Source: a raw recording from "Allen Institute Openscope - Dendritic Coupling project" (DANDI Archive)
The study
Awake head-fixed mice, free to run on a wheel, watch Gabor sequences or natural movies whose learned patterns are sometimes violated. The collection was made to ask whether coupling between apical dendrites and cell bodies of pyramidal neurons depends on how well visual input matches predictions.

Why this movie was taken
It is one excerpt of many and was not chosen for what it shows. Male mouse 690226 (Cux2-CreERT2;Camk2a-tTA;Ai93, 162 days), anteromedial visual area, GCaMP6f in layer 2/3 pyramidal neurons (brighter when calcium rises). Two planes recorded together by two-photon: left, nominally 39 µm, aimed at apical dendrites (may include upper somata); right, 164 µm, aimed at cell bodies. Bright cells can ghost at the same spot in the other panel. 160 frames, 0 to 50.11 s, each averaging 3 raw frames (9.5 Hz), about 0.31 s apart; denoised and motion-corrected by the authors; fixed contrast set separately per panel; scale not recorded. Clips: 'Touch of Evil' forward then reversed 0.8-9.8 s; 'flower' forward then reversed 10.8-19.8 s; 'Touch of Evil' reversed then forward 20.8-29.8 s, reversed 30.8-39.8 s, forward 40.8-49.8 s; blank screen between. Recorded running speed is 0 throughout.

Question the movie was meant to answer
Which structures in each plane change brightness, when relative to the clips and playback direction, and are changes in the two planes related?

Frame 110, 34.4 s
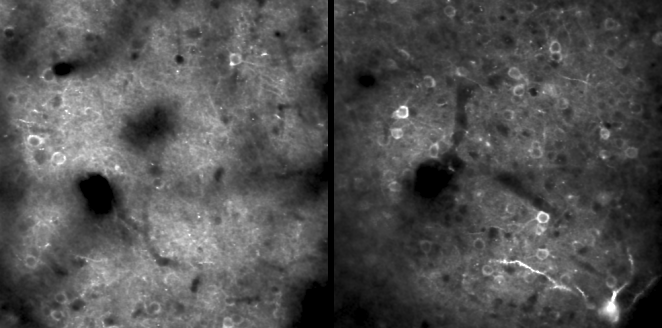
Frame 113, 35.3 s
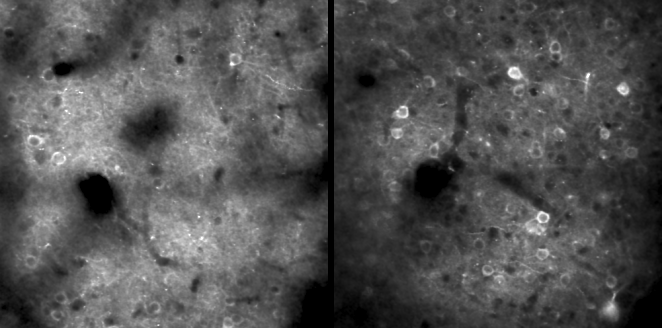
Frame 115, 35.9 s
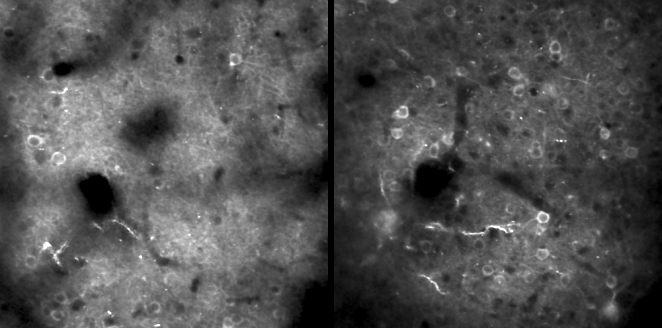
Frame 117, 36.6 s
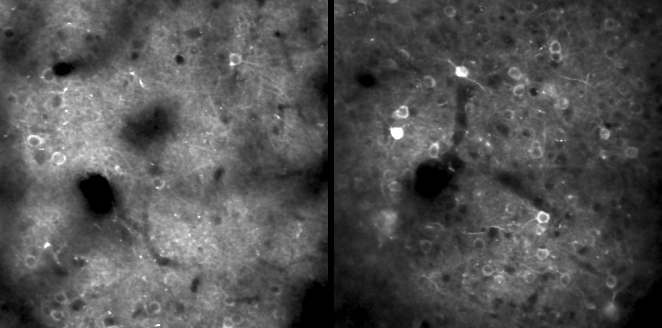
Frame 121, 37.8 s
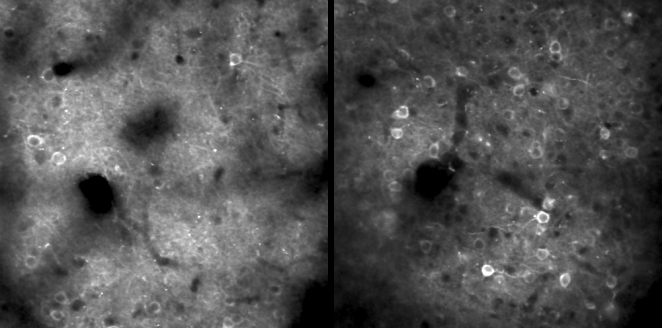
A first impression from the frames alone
Presumed apical tuft silent in one strong burst and strongly lit in another of similar deep brightness. Frames: soma and long deep branches blaze at 34.0-34.4 s while the usual shallow fragments stay dark. At 41.0 s similarly bright branches are accompanied by strong fragments, as at 0.9, 12.6, 22.4 and 25.8 s. The shallow plane is in register and unblurred at 34.4 s. Established: spikes do not always invade distal tufts, and inhibition or local input can gate this. Inference: the tuft is conditionally decoupled, or the fragments belong to a frequent partner cell. This bears directly on the dataset's question and the background does not predict it within one cell.

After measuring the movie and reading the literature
Neuron's upper branches can skip a strong burst
In what appears to be one mouse visual-cortex neuron, upper branches that lit up with most strong bursts stayed dark in one of eleven strong bursts over three days, and were only weakly lit in two more.

The claim needs three tests I could not run: tracing the fragments to the soma, looking at undenoised frames, and recording spikes or inhibition. What follows is limited by that.

Seen: a deep neuron at the lower right of the main movie fires six strong calcium bursts and a smaller one. Five short shallow fragments above it light in five of the six. At frame 110 (34.4 s) they rise 33 units against 526-846 elsewhere, while deep branch, right branch, trunk and soma peak at ordinary levels. Focus and position are unchanged, unclipped branches show the burst was not small, and residues match a ghost of bright deep structure. Two measurements go the other way: the deep branch transient was the shortest of the six by area, and one small deep segment was dimmer.

What looks like the same cell and fragments returns in two later sessions. On the next day the fragments rise about 770, 127 and 67-84 in three strong bursts of similar trunk size. The weakest is graded between fragments, and beads in the same plane, selected on other bursts, still light. Two days after the main movie both bursts recruit the fragments. In all, 8 of 11 strong bursts recruit them, 1 omits them and 2 are weak. Two other large cells showed no omission.

One-cell identity is inferred: six of six fragment peaks match deep bursts in the main movie, with correlation 0.87 against at most 0.28 after shifting. A search of both planes for a cell body that follows the fragments and skips frame 110 found none, while the matching control search found the deep cell. Against it, fragment and trunk sizes are poorly related the next day (r 0.28). I give conditional tuft recruitment 70% and a partner cell out of view 22%.

Could processing have made it? Each frame averages three raw frames, panels are shrunk, clipped and denoised. These cannot readily erase an event that elsewhere lasts 2-4 frames, but a very brief one could be lost. The excerpts are 480 of about 37,460 raw frames each, so 1 of 11 is not a rate.

The cause is untested, and playback direction is not supported as the gate.

The record reports no such event. Francioni and colleagues, the nearest paper opened, already describe relatively large soma and trunk transients missing distally in layer 5 of V1. What remains new is one presumed layer 2/3 example in area AM followed over three days: a good illustration of a known phenomenon.

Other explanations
1. Partner cell: the fragments belong to another neuron that usually bursts with this one. About 22%. For: no traced trunk; loose amplitude relation in rec_15985607 (r 0.28); shift margins are smaller there and in rec_15985631; small fragment-only bumps at frame 97 (about 76) and 49 (about 54). Against: 6 of 6 coincident peaks in the main movie, persistence over three sessions, no such soma found in either plane. A soma outside both planes or hidden by the dark edge remains possible. Test needed: z-stack.

2. Denoising or 3-frame averaging hid a very brief tuft event. About 4%. Not testable without raw frames. Against: coupled fragment events last 2-4 displayed frames and the deep branches survive the same processing.

3. Axial motion. About 3%. Against: correlations 0.974 at 110 and 0.970 at 134; beads lit at 134; the fragments remain visible in sessions at nominal 39, 48 and 54 µm. For: the small dim piece of deep branch at 110.

4. Smaller deep burst hidden by clipping. About 1% at 110, since unclipped branches peak normally. A shorter burst or different spike pattern is not excluded and would be a mechanism for the main explanation.

5. Crosstalk makes the fragments: rejected.

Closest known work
PMC6974354 (Francioni 2019, opened): nearest. Same: awake mouse visual cortex, two planes of one neuron, asymmetric coupling, about 40% of somatic events attenuating towards the tuft, and explicitly some relatively large soma and proximal-trunk transients not detected distally, with active inhibition along the trunk suggested. Its Figure 3B,C caption and Video 2 describe this kind of event. Differs: layer 5, V1, larger sample. Left as new: one presumed L2/3 cell in AM, re-found over three days, with one omission at ordinary deep peak.

PMC6821494 (Kerlin 2019, opened): L2/3 soma and dendrite imaging, motor cortex; most dendritic transients coincide with global events, amplitudes compartmentalised by branching. The passages read stress dendrite-without-soma events.

PMC13050696 (review, opened): backpropagation failure, branch-specific failure and trial-to-trial variability in tufts.

PMC9233502 (opened): L2/3 tuft branches of one neuron usually similar, occasionally local; anaesthetised auditory cortex.

PMC10860604 (opened): same programme, different neurons.

PMC13537764: abstract only. Waters 2003 on L2/3 tufts: cited in PMC13050696, not found or read.

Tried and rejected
- Lateral motion, frozen frames, clipping, crosstalk: rejected.
- Broad dimming of the shallow plane at 110: not seen (local mean +16.8).
- A streak near (262,205) at 110: it also lit around frames 96-99 and 105-108.
- Partner soma in view, main movie: none found. The same search in rec_15985607 gave three fragments plus two distant patches with low correlation (0.07, 0.32).
- First draft's "near all-or-none": dropped, because burst 134 and burst 87 are graded.
- Bead masks chosen on frame 134: replaced by masks chosen on other bursts.
- Generality: two other large deep cells showed no omission. Second cell in the main movie, 5 of 5 bursts with shallow signal, ratio 0.16-0.34; third cell in the other two movies, shallow partners lit in all 8 strong bursts. Their identities are unverified. So omission is seen in 1 of 3 cells.
- Failed scripts (empty mask; indexing error) redone; the blank frame-4 map in a check came from a missing baseline.

